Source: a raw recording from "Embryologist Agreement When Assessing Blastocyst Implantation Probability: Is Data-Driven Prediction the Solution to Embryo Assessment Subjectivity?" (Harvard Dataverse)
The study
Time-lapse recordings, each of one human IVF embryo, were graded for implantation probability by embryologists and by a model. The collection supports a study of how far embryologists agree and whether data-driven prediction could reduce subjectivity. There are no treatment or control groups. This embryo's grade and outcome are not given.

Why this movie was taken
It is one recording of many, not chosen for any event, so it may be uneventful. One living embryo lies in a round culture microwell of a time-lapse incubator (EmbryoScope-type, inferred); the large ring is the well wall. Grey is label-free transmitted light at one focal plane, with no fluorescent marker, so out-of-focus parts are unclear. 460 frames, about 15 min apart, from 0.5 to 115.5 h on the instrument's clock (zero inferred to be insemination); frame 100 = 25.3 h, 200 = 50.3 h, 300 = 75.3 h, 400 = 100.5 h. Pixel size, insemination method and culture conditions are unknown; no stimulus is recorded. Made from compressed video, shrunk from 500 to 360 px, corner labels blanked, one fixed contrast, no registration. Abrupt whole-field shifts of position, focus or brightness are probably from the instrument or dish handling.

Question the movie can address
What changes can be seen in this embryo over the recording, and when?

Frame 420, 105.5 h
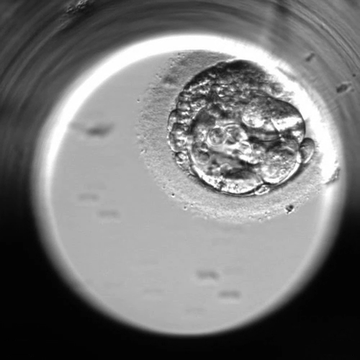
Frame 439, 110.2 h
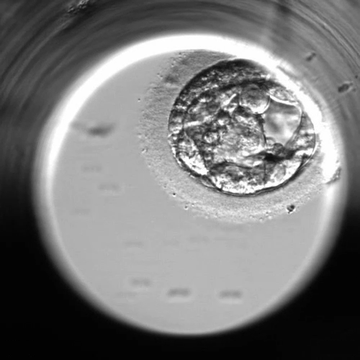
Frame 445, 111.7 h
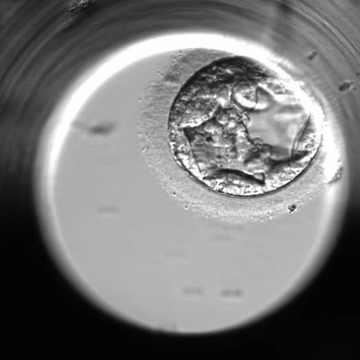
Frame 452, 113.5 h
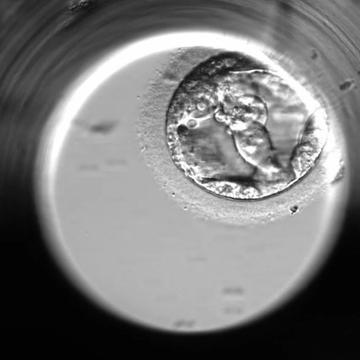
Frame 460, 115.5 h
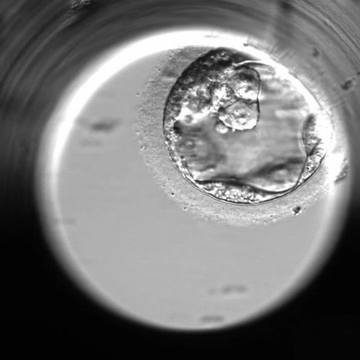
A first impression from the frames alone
A bridge across the blastocoel parts, leaves a mound, and recoils over about an hour. The column spans the cavity at 113.5 h, its foot parts by 114.2 h, and the free end is pointed at 114.5 h, blunt at 114.7 h and retracted at 115.5 h. This resembles a natural tension-release experiment: stretching as the cavity expands, adhesive failure at the foot, then slow rounding. Recoil time could report tension and viscosity without any cutting. With 15 min sampling, the initial fast phase is not resolved.

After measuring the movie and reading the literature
Inner cells let go of the opposite wall
In one human embryo, a column of inner cells that crossed the growing fluid cavity came away from the opposite wall within about half an hour, rounded up within about another half hour and was then drawn back with the rest of the inner cluster; what made it let go was not tested.

Limits first: gradual narrowing of the foot was seen by eye but not confirmed by an outline-free measurement, and cause could not be tested, because there is one focal plane, no label and 15 min sampling.

Between 113.5 and 115.5 h this human embryo changes from a blastocyst whose cavity is crossed by a column of inner cells to one with a clear cavity and a compact inner cluster. This is one event in one main movie. The column still reaches the lower wall at 114.0 h, is at or near parting at 114.25 h, has a pointed free end at 114.5 h and a blunt one at 114.75 h. Texture where the foot had been falls to that of open fluid, while the inner cluster stays sharp, and a texture mask separates column from wall from 456 or 457 on at two of three thresholds. Drift is under half a pixel, with no repeated or spliced frame. Video compression, shrinking and hand outlining affect the pixel sizes but could not make the gap. Projection is a real limit: part of the cell, or a thin tether, may lie out of plane.

Earlier, the 'bridge' was a broad body of cells on the wall. One fluid space opened on the right, then another at lower left. In the half hour before release the lower cell narrowed (36 to 30 px) without lengthening (61.5, 62.1, 60.5 px), while blastocyst radius grew from 80.5 to 82.5 px. I favour loss of adhesion at the foot (about 0.6), but tension at release (about 0.25 as the main mechanism) is not excluded: the end was pointed and shortening was fast.

The 'recoil over an hour' is two things. The cell shortens, partly within one frame interval, and reaches an aspect ratio of 1.11 by 114.75 h. It then mainly rides up with the cluster and flattens on it: 15 of the tip's 29 px after 114.25 h are shared by the junction above (a check outlines). Outlined area falls by about half over 452-460, so neither tension nor viscosity can be extracted. Mitotic rounding is unlikely: a nucleus-like body remains and no division is seen.

Of three other embryos, one shows a similar release by eye with weak texture support, one probably does, and one does not: its thin string remains. Four embryos cannot say how common this is.

The nearest paper opened, PMC10366360, describes thin strings and proposes that blastulation elongates them. What is left as new is a described example of a thick column parting and rounding. The source paper could not be opened. That strings are leftovers of such contacts has suggestive support only: 2 of 4 frames, chosen after looking, and not found by a blind filter.

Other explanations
1. Rupture of a bridge under tension with viscoelastic recoil (the first reader's reading), about 0.25. For: thinning waist, pointed tip, about 25% shortening between 454 and 455, and gradual foot loss not confirmed by a check. Against: no lengthening over 452-454; about half of the later retraction is whole-cluster movement. 15 min sampling cannot separate it firmly from the best explanation, and both may act.
2. Mitotic rounding of the bridge cell, about 0.07. For: it rounds. Against: a faint nucleus-like body in 457-460 (by eye), separation precedes rounding, no division before the recording ends 1 h later.
3. Foot still attached in another plane, or focus/rotation artefact, about 0.05. For: area falls, one plane. Against: sharp tip, fluid-like gap, no drift or jump. A thin tether is not excluded.
4. Active protrusion retracting, about 0.03. For: fine spikes on the rounded tip. Against: it began as a broad body of cells.

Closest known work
Nearest opened: PMC10366360 (Joo 2023; passages and Discussion). Human time-lapse, strings between inner cell mass and mural trophectoderm in 81.2% of embryos; suggests strings form around compaction and that blastulation elongates them. Same: cavity expansion drawing out inner-cell to wall connections. Different: thin strings, no thick column; no text match for detach, break, retract or tension. Left as new: only a described example of a thick cellular column parting and rounding.
PMC9366165 (opened passages): strings predict pregnancy; filopodia extend and retract with division; origin unresolved. No release of a cellular bridge in the passages read.
PMC6912163 (mouse, opened passages): fluid pockets coalesce; lumen expansion guides inner cell positioning. No bridge release in the passages read.
PMC8445475, PMC10656516 (abstracts only): lumen coarsening and hydraulic opening of contacts; theory or vesicles.
PMC8414168 (Eastick 2021): not in the collection. Ebner 2020, Salas-Vidal 2004, Fierro-Gonzalez 2013: known only as cited in the papers above.

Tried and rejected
Recoil-time estimate of tension and viscosity: rejected, since the main shortening falls within one 15 min interval, the cluster translates and area is not conserved. Pre-stretch from long axis: no lengthening at 452-454. Outline-free foot width: did not confirm steady narrowing; threshold 12 failed altogether. Blind line filter for a residual string: dominated by edges and background bands. Gap texture in QJED: weak, textured wall lies behind. Focus, drift and splice artefacts: checked and not found.

